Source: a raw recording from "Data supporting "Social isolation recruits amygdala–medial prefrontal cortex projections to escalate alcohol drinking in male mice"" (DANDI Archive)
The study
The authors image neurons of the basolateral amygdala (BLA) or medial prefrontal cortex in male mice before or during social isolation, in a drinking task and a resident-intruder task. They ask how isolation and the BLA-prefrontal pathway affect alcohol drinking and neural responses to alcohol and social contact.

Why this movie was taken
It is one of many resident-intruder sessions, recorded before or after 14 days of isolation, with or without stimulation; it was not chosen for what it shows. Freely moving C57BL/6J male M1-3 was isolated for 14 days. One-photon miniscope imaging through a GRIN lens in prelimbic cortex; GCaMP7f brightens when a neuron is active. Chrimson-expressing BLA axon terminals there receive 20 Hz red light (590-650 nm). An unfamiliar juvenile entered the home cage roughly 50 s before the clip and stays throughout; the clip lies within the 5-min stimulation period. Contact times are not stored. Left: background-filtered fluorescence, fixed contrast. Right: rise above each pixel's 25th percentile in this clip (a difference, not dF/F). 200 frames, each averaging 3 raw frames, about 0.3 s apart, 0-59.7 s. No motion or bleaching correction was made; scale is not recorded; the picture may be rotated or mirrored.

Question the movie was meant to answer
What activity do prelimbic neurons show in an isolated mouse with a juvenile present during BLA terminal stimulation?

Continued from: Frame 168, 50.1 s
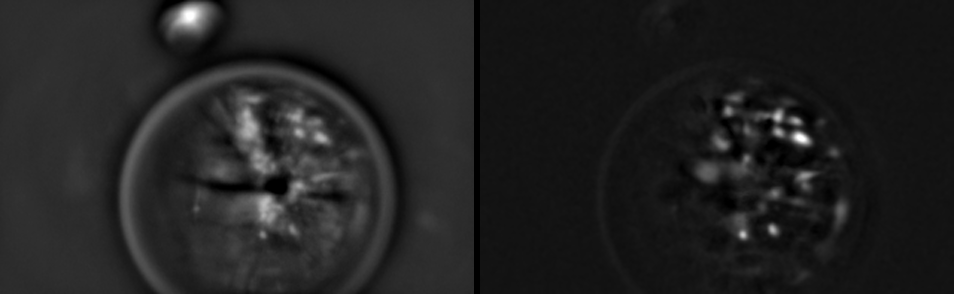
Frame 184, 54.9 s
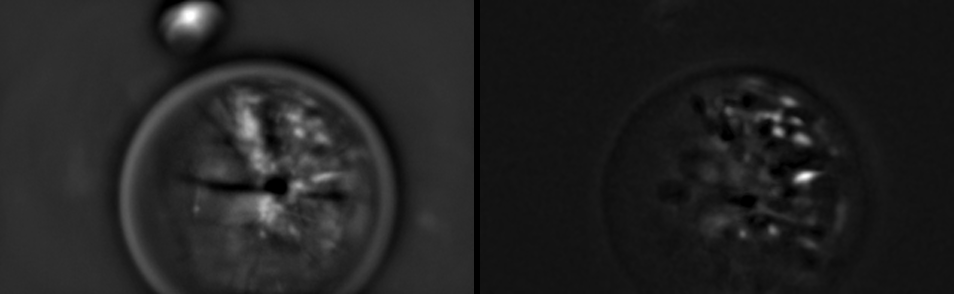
Prelimbic activity is concentrating in one cell beside the vascular gap while most other active sources fade. This wedge-shaped source was already moderate at 50.1 s, brightens by 51.0 s with the lens rim faint, pauses until about 52.5 s, and then climbs again to be the strongest in the field by 54.9 s, when the fluorescence view shows it too. Two rises in one place fit two bouts of spiking, each adding calcium faster than it is cleared. The taper could be a proximal dendrite, vessel shadowing or lens distortion.

The previously brightest cell falls to about half, while its neighbour strengthens to about 51.6 s before easing. A source nearer the upper lens edge rises steadily across the whole interval, tripling its signal, so even this cluster is not uniform. Beyond the gap, both compact cells decline over several seconds, and the deeper hazy patch and the curved source also fade. These declines run at the usual pace of calcium decay here, so they need not be caused by the wedge cell's gain.

The bands at 51.6 s come with a darkened rim and mostly vanish, so they are displacement; the later dark spot and thin line along the gap are similarly doubtful. Strong activity under constant 20 Hz drive again falls to one cell at a time.

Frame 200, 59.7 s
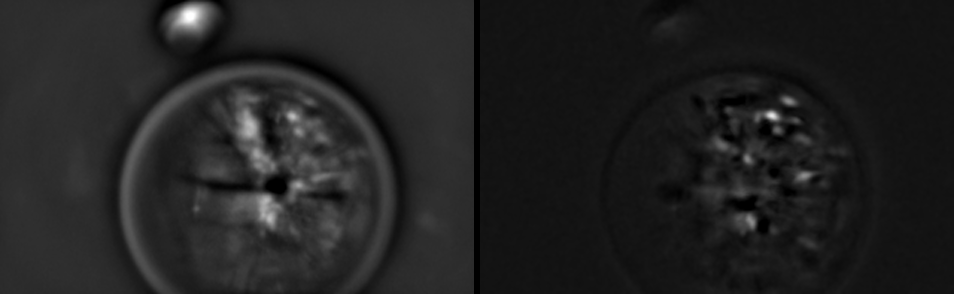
Prelimbic activity passes from the wedge-shaped cell beside the vascular gap to a compact cell in the cluster toward the upper lens edge. The wedge dims steadily from about 55.2 s to half its peak at 59.7 s, a pace typical of sources in these recordings, so it needs no more than calcium clearance after firing ends. The cluster cell emerges from a blurred bar by 56.4 s, peaks around 58.2–58.8 s at more than double its starting signal and stays bright, also standing out in the fluorescence view. A rise of about 4 s makes repeated spiking likely. Two neighbours weaken meanwhile, while the source nearest the lens edge rises modestly to 58.8 s. Separate inputs with slow decay could produce this divergence as well as local inhibition could; the deepening dark spot beside the bright cell may be the filter's shadow.

The patches near the gap at 59.7 s appear with altered dark spots and streaks, so they are probably displacement. A small spot already present at 58.8 s lies where a soma-like cell was active near 46 s, so that cell may be firing again. The clip thus ends with selective turnover under constant 20 Hz drive, but without an unstimulated or juvenile-free comparison in this mouse it cannot show what either contributes.

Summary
Prelimbic neurons balance recurrent excitation, local inhibition and long-range input, including glutamatergic BLA axons; GCaMP7f reports each cell's recent spiking. Throughout this clip, activity stayed sparse and passed between cells. One cell in a tight group climbed to a peak near 3 s, then declined smoothly, halving by about 11.7 s, while its companions peaked at other times. A large oval source, probably out-of-focus cells, rose from 9.6 to 11.7 s, then faded. A cell near the upper lens edge switched on at 14–15 s and peaked near 18.9 s, a second cell beside the vascular gap peaked at 20.7 s, a compact cell across the dark flank at 26.7 s and a cell beyond the gap at 30.9 s. At 22.2–23.1 s about eight sources began to rise within a second. Later peaks passed from one cell at 44.1 s to a wedge-shaped source at 54.9 s and a compact cell at 58.2–58.8 s. Rises of 1–7 s suggest repeated spiking. Falls were slow and alike, halving in about 3–10 s, so they show that strong firing ended but not that it tapered. Tissue shifts were small; the dark bands and many streaks that tracked the lens rim were mostly movement.

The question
Partly answered. With a juvenile present and BLA terminals driven at 20 Hz, prelimbic neurons show sparse, largely asynchronous activity: individual cells brighten for seconds, each at its own time, and on average their signals are uncorrelated. The frames at 11.7, 26.7 and 39.3 s show different active sets; 16.8–18.6, 42.0–44.4 and 54.9 s show strong single-cell recruitment. No sustained field-wide rise or silencing appears, although a tonic shift begun before the clip would be missed. Five recordings from other mice, with and without stimulation and before or after isolation, show similar sparse, seconds-long events, so this pattern is not by itself a signature of stimulation. The movie cannot say what stimulation, the juvenile or isolation contributes: it lacks a comparison within this mouse, contact times are unknown, and movement obscures weaker sources, including the patches near the gap at 59.7 s.

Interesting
1. Neighbours often change in opposite directions (3–6 s, 24–27 s, 55–59 s), but local suppression need not be the cause: cells fell no faster when a neighbour was rising (about 13% per second either way). I am fairly confident of the divergence, and doubt that it shows inhibition. Spike inference, electrophysiology and interneuron silencing would test it.

2. Signals halve in several seconds in all six recordings, far slower than the 0.3 s reported for GCaMP7f in visual cortex [PMC10060165]. Long bursts, calcium buffering by the indicator, blurred neighbouring cells or tapering firing could each contribute. I am confident of the slow decay, not of its cause. Apparent plateaus (0–10 s, 16–22 s, 42–46 s) are display saturation; rises of several seconds (37–44 s, 54–58 s) are better evidence of prolonged firing. Simultaneous recording of spikes and calcium would separate these.

3. About eight sources spread across the field began rising at 22.2–23.1 s, a cluster matched in only about 2% of time-shuffled versions. It followed a tissue jump at 21.9 s, so a movement or social event may have recruited them together. My confidence is low to moderate: it happened once. The lull at 34.8–36.3 s is weaker evidence, since pauses that long are expected by chance and two edge sources were still rising at its start. Synchronized video, head-motion and pupil recording, plus a calcium-independent reference channel, would help.

